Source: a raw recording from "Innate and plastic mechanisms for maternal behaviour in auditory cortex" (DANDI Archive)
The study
Isolated mouse pups emit ultrasonic distress calls, and females may retrieve them to the nest. The authors imaged calcium in excitatory or inhibitory neurons of the auditory cortex of mothers and virgin females while playing pure tones, pup calls, and calls morphed to be faster or slower. They ask how much cortical sensitivity to calls is innate, and how experience with pups and oxytocin shape it.

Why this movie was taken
It is one of many recordings made to compare sound responses across animals and sound sets; nobody chose it for what it shows, and it may be uneventful. Mouse M001 (C57BL/6), a lactating mother, left auditory cortex in vivo. One grey panel: a calcium indicator (type not recorded) in excitatory neurons, brighter as calcium rises with firing. Pup calls with changed intervals between syllables were played; sound times are not stored, so brightening cannot be matched to a particular sound. The clip runs 0 to 58.62 s (230 frames, about 0.26 s apart), an excerpt from raw frames 773-1006 of 2020. A 5-frame running mean (1.3 s) and spatial smoothing blur brief events; fine flicker is photon noise. Contrast is fixed; motion and bleaching are uncorrected. Scale not recorded; the picture may be rotated or mirrored.

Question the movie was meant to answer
Do excitatory neurons change in brightness while morphed pup calls are played, and if so which cells, when and for how long?

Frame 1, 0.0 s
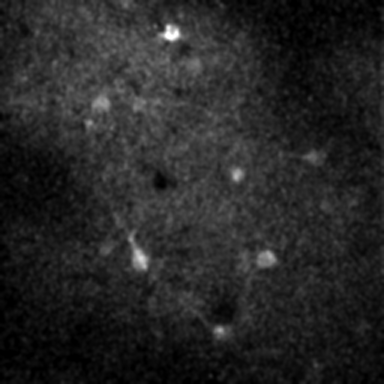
This is a living patch of a mother mouse's auditory cortex, where excitatory neurons receive sound-driven input from the thalamus and from neighbouring cortex, while local inhibition sharpens when they fire. Each burst of spikes opens voltage-gated calcium channels; calcium binds the indicator, fluorescence rises, and then falls over a second or so as pumps clear the ion. The experiment stretches or compresses the gaps between pup-call syllables, asking whether these neurons are tuned to the natural rhythm and how broadly. In other work, cortical responses to such sounds are sparse, so most cells may stay quiet.

About ten somata stand out from a dim haze of neuropil, the mesh of labelled dendrites and axons. One neuron shows a tapering process, probably a dendrite lying in the imaging plane, and two others send out thinner ones. The dark gaps are probably blood vessels in cross-section, though an unlabelled cell could also exclude the indicator. Neuropil fades toward several edges, perhaps from uneven expression or overlying vessels.

The brightest soma, apart from the others, may be firing, or may simply hold more indicator or more resting calcium. One frame cannot separate these; a rise and decay would show activity.

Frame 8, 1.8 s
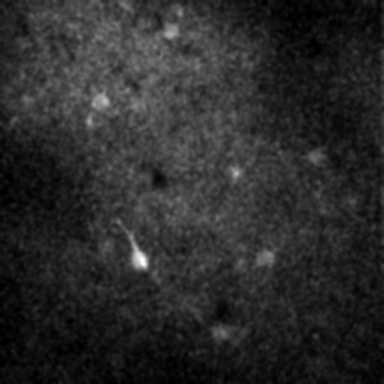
The neuropil, the mesh of labelled dendrites and axons, brightens by roughly 15% over the upper and lower-left field between about 0.5 and 1.8 s, while most somata dim. A wave of shared synaptic input could raise calcium there, but so could a small shift of the brain along the imaging depth, and one rise cannot separate them.

The neuron that began brightest is probably clearing calcium after a burst that started before the clip. Its signal above the surrounding neuropil falls to under half by 1.8 s, so its early brightness was not just high indicator content. Only the fall is visible, and averaging blurs its true speed. Two somata in the lower part of the field and the small one near the central dark gap dim too, a faint soma near the bright one disappears, and a thin process sharpens beside another cell. Calcium alone would not readily redraw fine structure this way.

The neuron with the tapering dendrite goes the other way: its soma brightens modestly and more of the dendrite becomes continuous. Firing could raise calcium in both, with spikes propagating back into the dendrite, but the same shift could bring the process into focus. No neuron yet shows a clear sound-like rise and decay.

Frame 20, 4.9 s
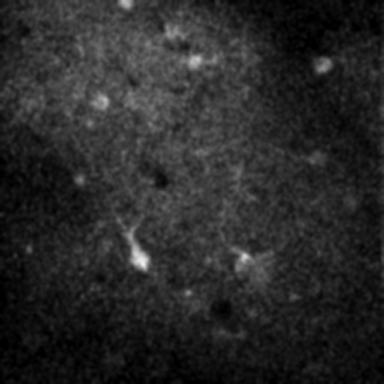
The brain is probably moving along the imaging depth, so the plane now cuts different parts of these neurons; any firing is mixed with that motion. The neuron with the tapering dendrite fades and its process shortens until about 3.8 s, then both recover within a second, but the dendrite returns forked. A calcium rise could reveal a dim branch, but other cells change shape too: the small soma beyond the central gap gives way to a faint streak, and a soma at lower right is replaced by a neighbour with a slanting process and diffuse, branching material.

From about 3.8 s, several somata also appear nearly together, at the top edge, near the upper gaps, and in the dim upper-right area. A shared sound response could do this, but the neuropil shows no matching rise, and the soma below the lower gap fades. Motion explains the mixture better, making the earlier reading of calcium clearance in the first bright neuron less secure.

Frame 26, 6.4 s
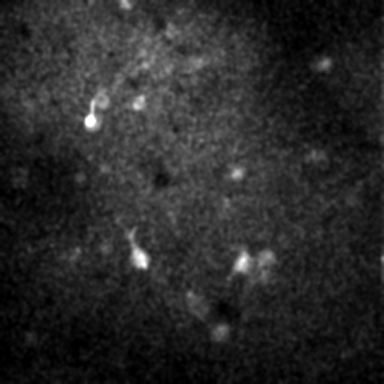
Several excitatory neurons probably fire within about a second of each other, while the brain also drifts in depth. The neuron beside the ring-shaped soma makes the strongest rise: a point at 5.4 s climbs steeply to saturation by about 6 s and gains a thin process, probably a dendrite filling with calcium. The ring-shaped soma almost touching it changes little in brightness, so refocusing alone is an unlikely cause, though the widening from a point leaves room for some. Averaging would stretch even a sudden burst into this ramp.

The left soma at lower right also climbs several-fold between 4.9 and 5.9 s, and the tapering neuron reaches saturation near 5.4 s before it begins to dim. Its fork shortens but is still visible. The upper neuropil only starts to brighten at the end, after these somata have risen.

Depth motion still contributes. The small soma beyond the central gap returns from about 5.4 s, followed by the soma below the lower gap; the soma near the upper gaps fades, and the slanting process at lower right gives way to compact somata. The ring-shaped neuron shows a clearer dim centre, probably a nucleus that excludes the indicator, cut nearer its middle. The central gap stays in place, as expected of a vessel running through the depth. No separate sound response can be identified.

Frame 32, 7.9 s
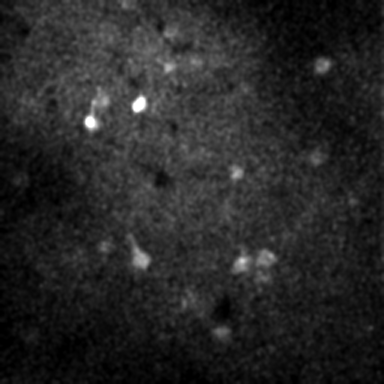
A second excitatory neuron, just beyond the ring-shaped soma, probably fires a burst within a second of its partner across the ring, the neuron with the thin neurite. Its soma is already in view at 6.4 s with a mottled interior, then brightens steeply until about 7.2 s and stays bright through 7.9 s, keeping its place and nearly the same outline. Spikes would load the cytoplasm with calcium faster than pumps clear it. Display saturation hides any peak or early decay, and averaging stretches the rise.

The neuropil of the upper and central field rises with it, by roughly a tenth, then falls back by 7.9 s while both somata stay bright. The ring-shaped soma between them barely changes, so the extra light is not simply brighter imaging. A brief wave of shared synaptic input that drives only some somata over threshold would look like this, whether started by a sound or by the cortex itself.

Depth motion has not stopped, so it could contribute. The ring loses its clear centre, and a small soma near the upper gaps appears and then fades. The tapering neuron's soma dims, and its fork disappears now. A later decay in the bright cell without reshaping would strengthen the case for firing.

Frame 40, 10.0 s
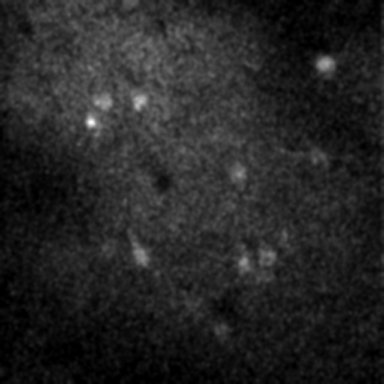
The neuron just beyond the ring-shaped soma is probably clearing calcium after its burst, some four seconds after the rise began and not yet complete. Its soma stays saturated through 8.2 s, then dims progressively from 8.7 s, fitting pumps removing calcium once firing slows. By 10.0 s less than half of the peak signal remains, and the mottled interior seen before the rise is visible again. The neuropil had already returned to its baseline by about 8.7 s, so the shared input probably ended well before the somata recovered. Averaging stretches this time course, so spike timing and any link to a call stay unknown.

The test I set, a decay without reshaping, is only partly met. Until about 9.2 s the soma mostly keeps its outline, but then it becomes lobed as the plane shifts again: a thin process appears beside the right-hand soma of the lower-right pair, and the tapering dendrite is lost and returns. The neighbour with the neurite also shrinks and loses that process, so motion may contribute to both declines.

The isolated upper-right soma brightens until about 9.2 s, reaching roughly double its level at 7.9 s, but changes shape too, leaving firing and refocusing unresolved.

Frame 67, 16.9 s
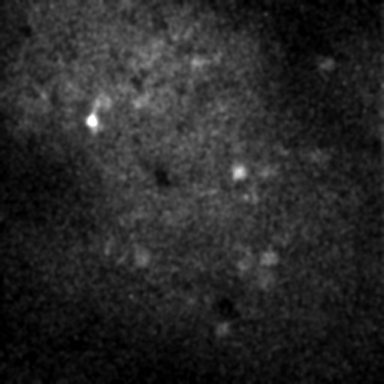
The right-hand soma of the lower-right pair probably fires a strong burst, giving the clearest calcium transient so far. It brightens steeply between about 10.5 and 11.5 s while its dim centre, probably the nucleus, still shows, stays saturated until about 13.5 s, then fades over the next few seconds to near its starting level by 16.9 s. A fast rise and slower fall fit spike-driven calcium entry followed by pumping. Its place and compact outline hold, and its left neighbour does not brighten with it, so refocusing alone is unlikely. The neuropil rises only slightly near 11 s.

Activity then appears elsewhere. The small soma beyond the central gap brightens between 14.6 and 16.1 s and stays bright; the neuron with the neurite, dim since about 12.3 s, surges between 15.9 and 16.9 s, while the adjacent ring-shaped soma does not. The neuropil starts to climb with this last surge, as it did near 6 to 7 s, so these two signals probably share an input. Both somata may be firing, but small neighbours and a process appear too, so depth motion contributes. The cells differ in order and partner, so firing stays sparse even with some shared input, and no call can be assigned. The isolated upper-right soma fades gradually, perhaps from falling calcium or slow drift.

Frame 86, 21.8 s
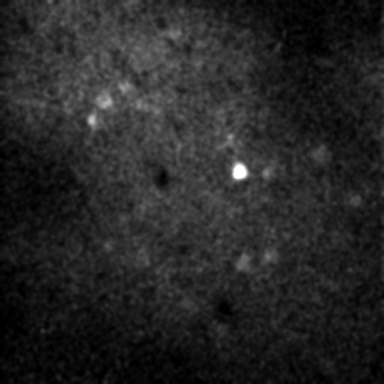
The neuron with the neurite stays in a prolonged burst while its partner across the ring-shaped soma gives a smaller response, and the neuropil around them swells too. The partner's signal roughly triples and falls again around 17.9 s; the upper neuropil is about 13% above its earlier level at 17.5 s, and the ring-shaped soma hardly changes. The same combination appeared near 7 s, so a recurring shared input is likely, though a repeated movement could imitate part of it. The neurite cell remains saturated until about 20.7 s, some four seconds, then fades steeply by 21.8 s as pumps outpace entry. That suggests repeated spiking.

The small soma beyond the central gap dims until about 18.4 s, then surges between 19.5 and 21.0 s and is still saturated at 21.8 s. It stays in place, its neighbours do not surge with it, and the neuropil rises only slightly. This second, stronger rise after a partial fall probably marks a new burst. A thin process appears close by from 21.0 s; it could be its dendrite filling with calcium, or another neurite entering focus.

Depth motion persists: around 19.5 s the lower-right group reshapes into two compact somata, the left one briefly brighter, and the isolated upper-right and lower-gap somata fade from view. No call can be assigned.

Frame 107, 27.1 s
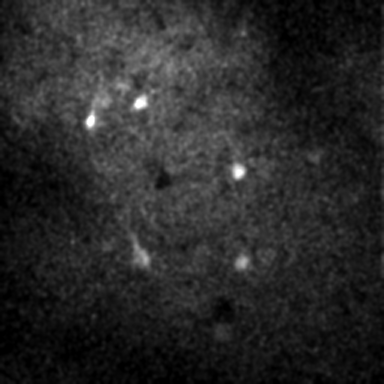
The two neurons flanking the ring-shaped soma probably fire together at the end of this interval, along with a strong swell of neuropil. Between 26.1 and 27.1 s both become saturated, while the neuron with the tapering dendrite brightens along with its process. The neuropil around the flanking pair rises about 15% by 27.1 s, the steepest such rise so far, as shared synaptic input would predict, whereas the ring-shaped soma shows no surge. The pair and this neuropil also rose together near 6 to 7 s and 17 s, so the event recurs about every 10 s. A regularly repeated sound or a slow cortical rhythm could explain this, and sound times are needed to choose. Depth motion probably contributes, since the soma below the lower gap becomes faintly visible too.

Earlier, the left soma of the lower-right pair probably fires alone. It brightens between 23.6 and 24.6 s, then fades through 27.1 s, while its right neighbour stays dim. The small soma beyond the central gap stays near saturation throughout, sagging slightly by about 25 s and rising again near 26 s, which suggests continued or renewed spiking rather than slow clearance alone. Whether the flanking pair decays in place will help separate firing from refocusing.

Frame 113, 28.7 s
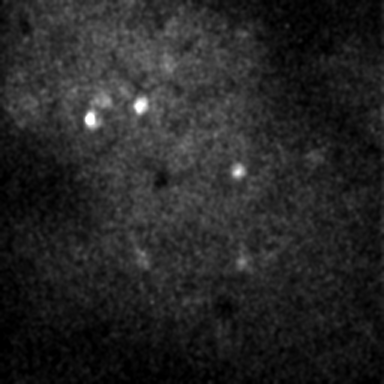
The two neurons flanking the ring-shaped soma probably keep firing, or clear calcium slowly, while the neuropil and the third member of the apparent group fall away. Both hold saturated signals for over 1.5 s; the one with the neurite even grows broader until about 27.9 s, then begins to shrink by 28.7 s. Their persistence in place favours sustained calcium over a brief refocusing, but saturation hides whether they have already passed their peaks.

The neuropil peaks near 27.6 s, about a fifth above its earlier level and the highest so far, then loses most of that rise by 28.7 s. Waning shared input would do this, with the somata lagging because their calcium load is larger; motion could add to it.

The tapering neuron loses its soma first, while its dendrite stays visible until about 28.2 s and then fades. Calcium clearance could dim both, but the changing shape suggests the plane also slides off the cell body. The soma below the lower gap gives way to faint streaks, and the neurite beside the ring recedes, so depth motion continues. The small soma beyond the central gap also begins to dim. The case for a three-cell joint response is therefore weaker; the flanking pair remains the best evidence.

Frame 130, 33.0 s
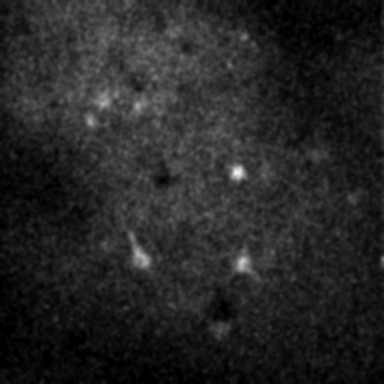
The two neurons flanking the ring-shaped soma probably stop their strong firing and clear calcium together. Both dim steeply between 28.7 and 30.2 s, then slowly to a faint level by 33.0 s, while the ring-shaped soma between them changes little. A paired decay in place, with a steady neighbour, supports shared activity in these two cells over refocusing, although their outlines shrink and some motion remains.

The small soma beyond the central gap probably fires again: it dims until 30.2 s, surges to saturation by 31.5 s, then partly falls. Its repeated bursts, out of step with the pair, suggest different inputs or tuning, but no call can be assigned.

Between 32.3 and 33.0 s the tapering neuron and a lower-right neuron brighten abruptly, both with clearer processes. Joint firing could fill soma and dendrite with calcium, but a long, thin stretch of the tapering dendrite had already come and gone, and the soma below the lower gap has returned since about 31.5 s, so depth motion probably contributes.

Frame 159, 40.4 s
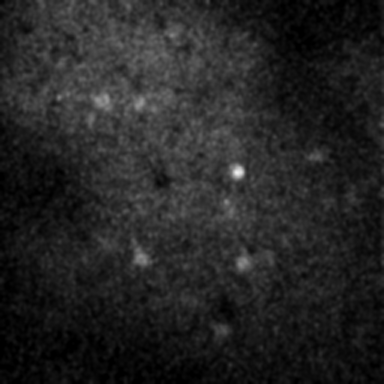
The left neuron of the lower-right pair and the tapering neuron probably fire together, followed by the small soma beyond the central gap. The lower-right cell continues its rise to saturation by 34.3 s, stays strong past 37 s, then fades in place to a faint soma by 40.4 s. The tapering neuron peaks with it near 34 s, at more than twice its recent level, with its dendrite bright as well, and both cell and dendrite brighten again near 36.9 s. The soma below the lower gap also brightens, and the lower-right cell's processes change direction with a spot above it at 36.9 s, so depth motion could produce part of this coincidence.

The small soma dims until about 35 s as pumps clear calcium, surges to saturation by 36.9 s, stays high past 37.9 s and has partly fallen by 40.4 s, in the same place with the same compact outline. Counting a small rise near 26 s, its surges now begin about 5 s apart from 15 s onward. Repeated sounds or spontaneous bursting could set this pace.

Of the flanking pair, the neuron with the neurite stays faint, but its partner nearer the central gap roughly triples to a modest peak near 38.7 s. This continues its rises near 6.4, 16.9 and 26.6 s, though with only a slight neuropil rise.

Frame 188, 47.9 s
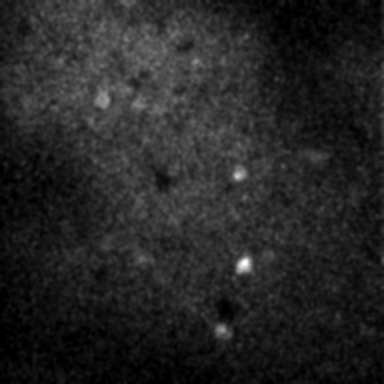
Two excitatory neurons, the small soma beyond the central gap and the left cell of the lower-right pair, probably fire nearly together. Both brighten steeply between 41.7 and 43.0 s and stay saturated at 44.0 s. The neuropil rises too, by well under a tenth, so some common input is possible, but each cell has also surged without the other, so any coupling is loose.

Their recoveries differ. The small soma fades steadily and is dimmer at 47.9 s than at 40.4 s, whereas the lower-right cell stays bright, perhaps because it keeps spiking or took in more calcium. Its thin process, visible at 43.0 and 44.0 s, is gone by 45.3 s; this could be a dendrite briefly filled with calcium.

Depth motion still contributes: the tapering dendrite sharpens at 43.0 s before that neuron fades, and small structures appear beside the small soma. This surge comes about 6 s after its last, keeping loosely regular input possible but unproven.

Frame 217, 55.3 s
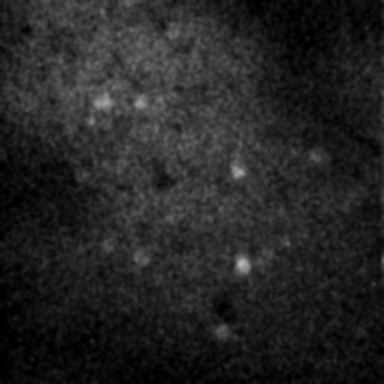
Two separate groups of excitatory neurons probably fire here. By 49.1 s the small soma beyond the central gap surges again, together with the flanking neuron nearer that gap; its partner across the ring-shaped soma stays dim, so that pair is not tightly coupled. The upper neuropil rises with them by about a tenth. The flanking cell has now risen near 6.4, 16.9, 26.6, 37.6 and 48.4 s, about every 10 s, which makes a regularly repeated input more likely but does not identify it as a call. It fades within about 3 s, whereas the small soma holds its calcium until 51.7 s, then falls. The small soma's own surge comes about 6 s after its last, so it does not keep the same interval.

The left lower-right cell, partly recovered by 49.1 s, surges to saturation at 51.7 and 52.7 s, then fades. The tapering neuron's soma and dendrite appear with it and fade too, as they also coincided near 34 and 43 s, so joint firing is possible. However, the soma below the lower gap brightens at the same time and sharpens its processes, as it also brightened near 34 s. A recurring depth shift, perhaps from the animal's movement, could therefore produce part of this coincidence.

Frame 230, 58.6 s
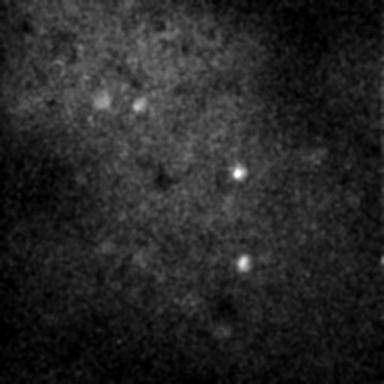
The left neuron of the lower-right pair probably fires another burst: calcium jumps between 55.8 and 56.3 s, stays saturated past 56.8 s, then declines as entry slows. A short process shows at the peak, probably a dendrite filling with calcium. The tapering neuron does not surge with it, so their earlier coincidence is not a fixed pairing.

The small soma beyond the central gap rises in two steps. The first, near 56 s, coincides with the lower-right cell's jump; the second carries it to its maximum near 58.1 s, while the lower-right cell is already fading. Its first step comes about 7 s after its last surge began, longer than the spacing of about 5 s between 15 and 36 s, so it does not keep one fixed interval.

The flanking neuron nearer the central gap fades by 56.8 s and rises several-fold by 58.3 s, again with a neuropil rise of nearly a tenth. This comes nine to ten seconds after its last surge, continuing the beat of about 10 s, although its outline is slightly reshaped and refocusing may contribute. Fine neurites come and go too.

Overall, a few excitatory neurons show repeated transients lasting seconds, some riding on brief swells of neuropil, amid depth motion. None can be assigned to a call.

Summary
In auditory cortex, thalamic and cortical inputs drive excitatory neurons while inhibition limits their firing. Spikes admit calcium, which brightens the indicator until pumps clear it. Over this minute, a few cells probably fired in repeated bursts while most somata changed little. The neuropil was not steady: around the two neurons flanking the ring-shaped soma it swelled by roughly 8–19% near 7, 17.5, 27.6, 48.7 and 58.4 s. The flanking neuron nearer the central gap rose with each swell, and modestly near 38 s, about every 10 s. Its partner with the neurite joined strongly at 6, 17 and 27 s, then stayed faint. The initially brightest neuron faded within about 3 s and never regained that level. The right cell of the lower-right pair peaked near 12 s. The small soma beyond the central gap surged near 15, 20, 30.5, 36, 42, 48.5 and 56–58 s, and the left lower-right cell near 5.5, 24.6, 34, 43, 52 and 56.5 s. Recoveries usually took a few seconds. Somata and processes also appeared and vanished together, so depth motion probably adds false rises and falls throughout.

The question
Partly. Some excitatory neurons brighten and fade during the session, but nothing shows that morphed calls caused it. The strongest cases rise and fall in place while a neighbour stays steady: the right lower-right cell (10.5–16.9 s), the flanking pair (rises at 6–7 and 27 s, fading over several seconds), and the left lower-right cell (23.6–27 s and 55.8–58.6 s). Bright phases last about one to four seconds, longer for the small soma (20–28 s), but averaging and saturation prevent exact peaks or durations. The recurrence of about 10 s in the flanking neuron and surrounding neuropil is the best hint of a sound-locked response. It rests on six events, and smaller rises near 23 and 54.5 s fall outside it. Neuropil waves of similar size occur in this mouse during tones, so waves alone do not mark calls. Without sound times, call-evoked and spontaneous firing cannot be separated.

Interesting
1. The flanking neurons and their surrounding neuropil rise together, with a similar spatial pattern near 7, 17.5 and 27.6 s, about 10 s apart. Repeated sound could drive this; so could a slow cortical rhythm, or movement, which tones alone can trigger in mice (PMC13326863). The swells are fairly certain, the regularity moderate, the cause unknown. Test with recorded sound times, randomised spacing, silent periods, and whisker and pupil video.

2. The ring-shaped soma stays nearly steady beside neurons that surge. It may lack their input, or respond poorly. Its dim nucleus argues against overfilling with indicator, since nuclear filling is a recognised sign of indicator damage (PMC9699699, for GCaMP; the type here is unrecorded). Its steadiness is fairly certain, the reason a guess. Test with motion-corrected trials, a broad sound set, and paired recordings.

3. The small soma and left lower-right cell burst repeatedly, but on different and drifting intervals: about 5 s lengthening to 6–7 s in the first, often about 9 s in the second. Changing call tempo, or intrinsic slow activity, could do this. Confidence is low, because events are few. Test whether the rhythm follows changed sound spacing and persists in silence.

